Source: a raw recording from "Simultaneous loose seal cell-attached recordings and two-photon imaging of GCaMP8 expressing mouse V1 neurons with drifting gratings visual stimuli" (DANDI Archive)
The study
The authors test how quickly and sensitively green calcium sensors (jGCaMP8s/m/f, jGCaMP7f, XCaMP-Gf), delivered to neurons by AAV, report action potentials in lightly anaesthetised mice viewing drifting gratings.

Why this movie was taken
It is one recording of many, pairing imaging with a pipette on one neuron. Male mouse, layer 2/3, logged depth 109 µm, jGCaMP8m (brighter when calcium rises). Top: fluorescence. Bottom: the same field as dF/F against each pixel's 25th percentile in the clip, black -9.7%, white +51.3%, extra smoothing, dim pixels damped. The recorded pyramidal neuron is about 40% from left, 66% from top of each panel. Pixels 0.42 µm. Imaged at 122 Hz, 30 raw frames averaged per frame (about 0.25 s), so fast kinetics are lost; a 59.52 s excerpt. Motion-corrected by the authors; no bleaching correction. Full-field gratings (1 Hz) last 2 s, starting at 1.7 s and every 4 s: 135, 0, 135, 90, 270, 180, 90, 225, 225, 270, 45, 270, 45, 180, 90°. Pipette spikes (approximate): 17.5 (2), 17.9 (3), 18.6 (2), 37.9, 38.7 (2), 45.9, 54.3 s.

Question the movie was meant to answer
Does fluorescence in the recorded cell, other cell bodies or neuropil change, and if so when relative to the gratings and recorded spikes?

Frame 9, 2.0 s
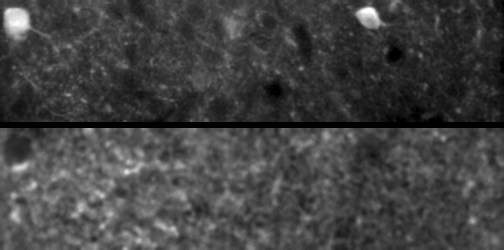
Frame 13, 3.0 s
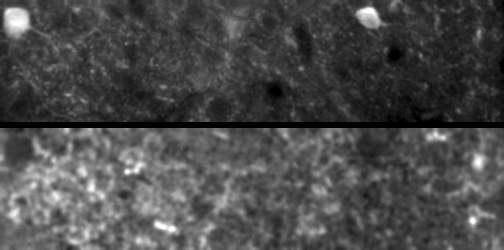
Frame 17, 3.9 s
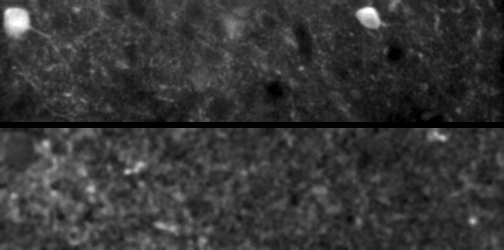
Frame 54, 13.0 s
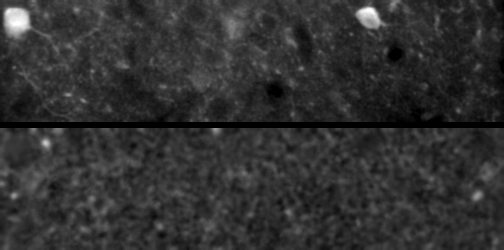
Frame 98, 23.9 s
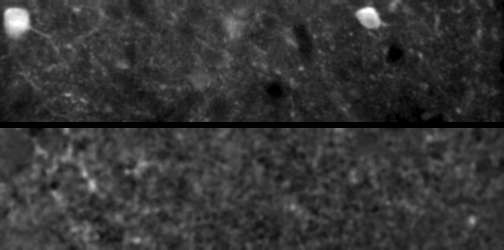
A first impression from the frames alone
A neurite that flares repeatedly in the blanks, often late in them. Seen: this process stands out at 1.5, 8.4, 13.5, 25.3, 28.8 and 33.4 s, strongest at 25.3 and 33.4 s, and is fading at 33.9 s. All the clear events fall in blanks; four of the six are within about 0.4 s of the next onset. The adjacent bright soma stays flat, so the neurite need not belong to it. The notes treat only a few of these flares, as local or spontaneous. Inference: it may belong to a grating-suppressed cell, rebound as inhibition wanes, or follow the regular 4 s schedule. Only sampled frames were inspected here, bright neuropil could hide events during gratings, and small movements beside a bright soma can mimic flares. The high amplitude and oblique shape, different from the crescent along the soma's lower edge, make pure motion less likely.

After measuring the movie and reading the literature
A nerve branch that lights up between pictures
In an anaesthetised mouse's visual cortex, one small nerve-cell branch showed 18 of its 20 clear calcium flares while the screen was plain grey, mostly in the second half of the pause, and was nearly quiet while moving patterns were shown; why is not known.

First, what could not be tested. The blanks have one fixed length, the owner cell is outside the field, and the frames are averaged, so suppression, rebound and anticipation cannot be separated by experiment here. One test also weakens the claim: without neuropil subtraction the average signal is no higher in blanks than in gratings (7/14 cycles, p=0.9), although the peaks still are (13/14, p=0.001).

What is seen is a short oblique process that enters from the top edge and brightens towards it. Of its 20 clear flares, 18 fall in grey blanks and 2 in gratings. Eleven of 14 full blanks hold at least one; three hold none. With neuropil removed, blank exceeds grating in 14 of 14 cycles, and three other background rings give 13-14 of 14. The first reader chose this process by eye, so I tested the nine cycles he did not list: nine of nine agree (p=0.004). Correcting over all flaring placements gives p=0.0015 in this movie and 0.019 over six.

Activity is near zero at grating offset, builds over 0.5-1 s, stays high, and fades within about half a second of the next onset. The far end of the process is less exclusive, with 6 grating events against 16. Added events of 20% are recovered in 95% of grating frames, but 15% events in only 42%.

Motion is unlikely. No rigid shift reproduces the flare images, and shift regressors change nothing. Weak counter-signs remain: a 0.27-0.29 correlation with y-shift and a 1% larger, brighter neighbouring soma in flare frames. The recorded neuron is an unlikely owner: none of its 7 spike groups brings a flare.

Other movies do not clearly repeat it. None of five has a comparable peak effect; two have a borderline mean effect.

My inference is a dendrite of an off-field neuron that gratings hold down. That cause is untested, tuning is unresolved with one to three cycles per direction, and no dip below baseline is seen. Rebound after the grating remains possible.

The source paper scores cell bodies that increase to gratings and takes the last 0.7 s of the blank as baseline, so it would miss this. V1 cells suppressed by gratings of all directions are known, chiefly VIP cells (PMC7591255), and delayed reactivation follows brief flashes (PMC4537103). What is left as new is one well-timed example in one process of one animal.

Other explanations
1. Motion or z-shift: about 4%. Shifts <0.2 px; best rigid shift predicts -37 to +14 units in 7 flare frames that show 65-169 (r2<=0.035); shift regressors leave 14/14. Against me: the neurite trace correlates 0.27-0.29 with y-shift, left-soma area and brightness are about 1% higher in flare frames (p 0.03-0.04, uncorrected), and the left soma is faintly positively correlated in blanks (a check map). Z-shift was checked only by landmarks, not measured.
2. Grating events hidden by neuropil: about 10%. Events >=20% would be seen; <=15% often missed. Mean effect depends on subtraction; peak effect does not.
3. Selection by eye: about 8%. Field-wide p=0.0015, six-movie p=0.019, hold-out 9/9.
4. Rebound or delayed off-response: about 20%. The 0.5-1 s delay fits; variable timing and 3 empty blanks do not.
5. Anticipation of the fixed 4 s schedule: about 3%. Untestable with fixed blanks; no positive evidence.
6. Recorded neuron is the owner: unlikely. 0 of 7 spike groups gave an event (max 9.1 vs threshold 10.5), and the large flares at 20.9, 25.3, 33.4, 49.4 and 53.0 s had no detected spikes. Local dendritic events without spikes are not excluded.
7. Left bright soma is the owner: unlikely (-0.3% at flare peaks), but it hardly responds to anything, so silence is weak evidence.

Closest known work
PMC7591255 (opened by keyword), nearest: in mouse V1, high-contrast gratings of all directions suppress many VIP neurons below blank level; such suppression is rare in other Cre lines. Same: active in blank, low for gratings. Differs: identified cell bodies and a below-baseline drop; here one unidentified process, floor only, anaesthetised.
PMC4537103 (opened by keyword): V1 neurons reactivate 0.4-2 s after 17-50 ms grating flashes in awake mice. Same: similar delay. Differs: flashes, an early response too, orientation-selective.
PMC6119723 (abstract only): suppressed-by-contrast retinal ganglion cells.
PMC5519560 (abstract only): grating-driven neuropil in mouse V1, as in the background here.
PMC10060165 (opened): source.
Left as new: only the example in a neurite, and its 0.5-1 s delay.

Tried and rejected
Circular shift of event times gave 0.04-0.22. Under a strict 4 s schedule it measures only how concentrated events are, so I used per-cycle pairing, Rayleigh, sign-flip max-t and a hold-out.
A first detector with a 10 px Gaussian background ranked the neurite first in its movie but only at p=0.0067; it removes much of the process.
Another compact-event count over the field gave 53 grating and 74 blank events, so blanks are only mildly favoured overall.
Other weak blank-only sites: a right-edge cell body in this movie (0/8, 0/11 events), one region in rec_15971984 (0/6) and one in rec_15972018 (0/6-8, p 0.17-0.96).
Sought and not found: direction preference, link to pipette spikes, distant correlated partner.
Projection, averaging, excerpting: one plane, no depth projection. The 30-frame average blurs events to 0.25 s but cannot create phase locking to the gratings. The percentile-baseline panel is not the cause: the fluorescence panel, with its own baseline, shows the same events. The excerpt covers raw frames 11737-19026 of 19520; earlier cycles were unseen, so the result may not hold throughout.

